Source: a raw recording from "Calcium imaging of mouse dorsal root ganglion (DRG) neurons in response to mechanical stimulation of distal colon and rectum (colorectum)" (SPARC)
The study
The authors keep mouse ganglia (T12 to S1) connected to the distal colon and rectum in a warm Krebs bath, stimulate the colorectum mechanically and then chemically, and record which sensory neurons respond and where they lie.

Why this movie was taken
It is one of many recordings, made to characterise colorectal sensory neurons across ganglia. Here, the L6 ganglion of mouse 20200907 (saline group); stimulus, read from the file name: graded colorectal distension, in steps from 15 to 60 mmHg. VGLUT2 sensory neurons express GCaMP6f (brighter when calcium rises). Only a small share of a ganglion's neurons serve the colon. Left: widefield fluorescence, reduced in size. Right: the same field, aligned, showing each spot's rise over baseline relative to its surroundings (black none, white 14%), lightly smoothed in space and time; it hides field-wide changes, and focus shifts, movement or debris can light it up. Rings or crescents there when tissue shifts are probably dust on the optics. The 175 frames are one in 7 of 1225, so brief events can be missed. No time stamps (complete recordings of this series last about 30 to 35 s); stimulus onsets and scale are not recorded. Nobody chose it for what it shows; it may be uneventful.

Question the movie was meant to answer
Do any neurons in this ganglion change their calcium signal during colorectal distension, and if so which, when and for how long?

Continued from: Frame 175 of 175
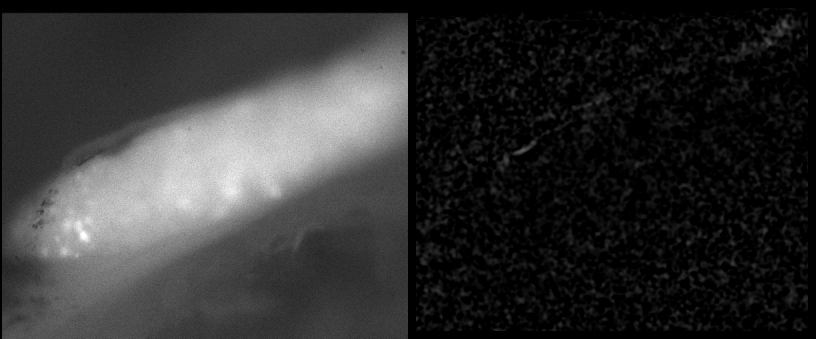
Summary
Sensory neurons in the L6 ganglion carry signals from the periphery. When stretch makes a colorectal ending fire, spikes run up the pelvic nerve, can invade the soma, open calcium channels and brighten GCaMP6f; pumps and buffers then restore rest. Most VGLUT2 neurons showed no convincing rise. Activity centred on a leading cell near the tapered end and one neighbour. The ganglion itself was pulled sideways four times, each time farther, for about five seconds with brief partial returns between. Times below assume a recording of about 33 s.

- First displacement, about 1 to 6 s (frames 7 to 31): the leading cell rose from frame 10, with weaker marginal patches, and faded after the return.
- Second, about 7.5 to 12 s (frames 40 to 64): the leading cell rose from frame 42 and the neighbour just after; both faded by about frame 71.
- Third, about 14 to 18 s (frames 73 to 97): both climbed steeply, held a strong plateau, then declined unequally to about frame 105.
- Fourth and largest, about 20 to 24 s (frames 105 to 129): the leading cell was raised until about frame 137; the neighbour rose only briefly at the start.
- After it, about 25 to 30 s (frames 131 to 157): the neighbour rose and faded.

The ganglion ended quiet. A small soma at the opposite margin, raised at the start, dimmed with each displacement and brightened with the first two returns, so its fading is mainly positional.

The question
Probably yes. Two neighbouring neurons near the tapered end changed their calcium, and a third soma farther along the margin flickered weakly. No pressure was recorded, but the displacements mark its likely steps. They begin 33 frames apart and last about 25 frames, and two other recordings of this ganglion move at almost the same frames, as a programmed stimulus would. An earlier study with this type of preparation used 15, 30, 45 and 60 mmHg for 5 s each (PMC6513768), which fits closely if the recording lasted about 35 s. On that reading the leading cell responded to all four steps, each time within about 0.6 s of the shift, staying raised for about five seconds. That is how low-threshold muscular or muscular-mucosal afferents behave in that study. The neighbour responded to the second and third steps and after the fourth, so its class is uncertain.

Movement does not explain the pair. The ganglion lies at about the same place during the third plateau and at the end, with pigment spots beside the cells about equally sharp, yet the pair is bright only in the first. Steadily bright somata nearby changed little. Focus could still alter the size of the responses, and the weak, blurred patches remain insecure.

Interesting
1. The neighbour fell nearly silent in the largest step and fired after it. A second recording of this ganglion, probably at another depth, shows a pair in the same arrangement doing the same, so this is fairly likely real. Block of spiking under strong stretch, rapid adaptation, or a response to gut contraction on release are guesses. Test by recording its axon or soma, holding 60 mmHg alone, and relaxing gut muscle.

2. The leading cell was strongest in the third step, not the fourth. Its raw signal was about 26, 33, 55 and 31 units in the four steps. Saturating or adapting firing is possible, but the ganglion was farthest displaced in the fourth, so blurring may contribute; in the second recording the third and fourth were nearly equal. Test with refocusing during each step or a calcium-insensitive marker.

3. Two adjacent neurons were active together, then separately. They could share a target in the gut wall. Coupling through satellite glia increases after colonic inflammation in mice (PMC4602093), but this animal was in the saline group and the pair often acted apart, so coupling is only a weak guess. Test with gap-junction blockers and retrograde tracing from the colon.

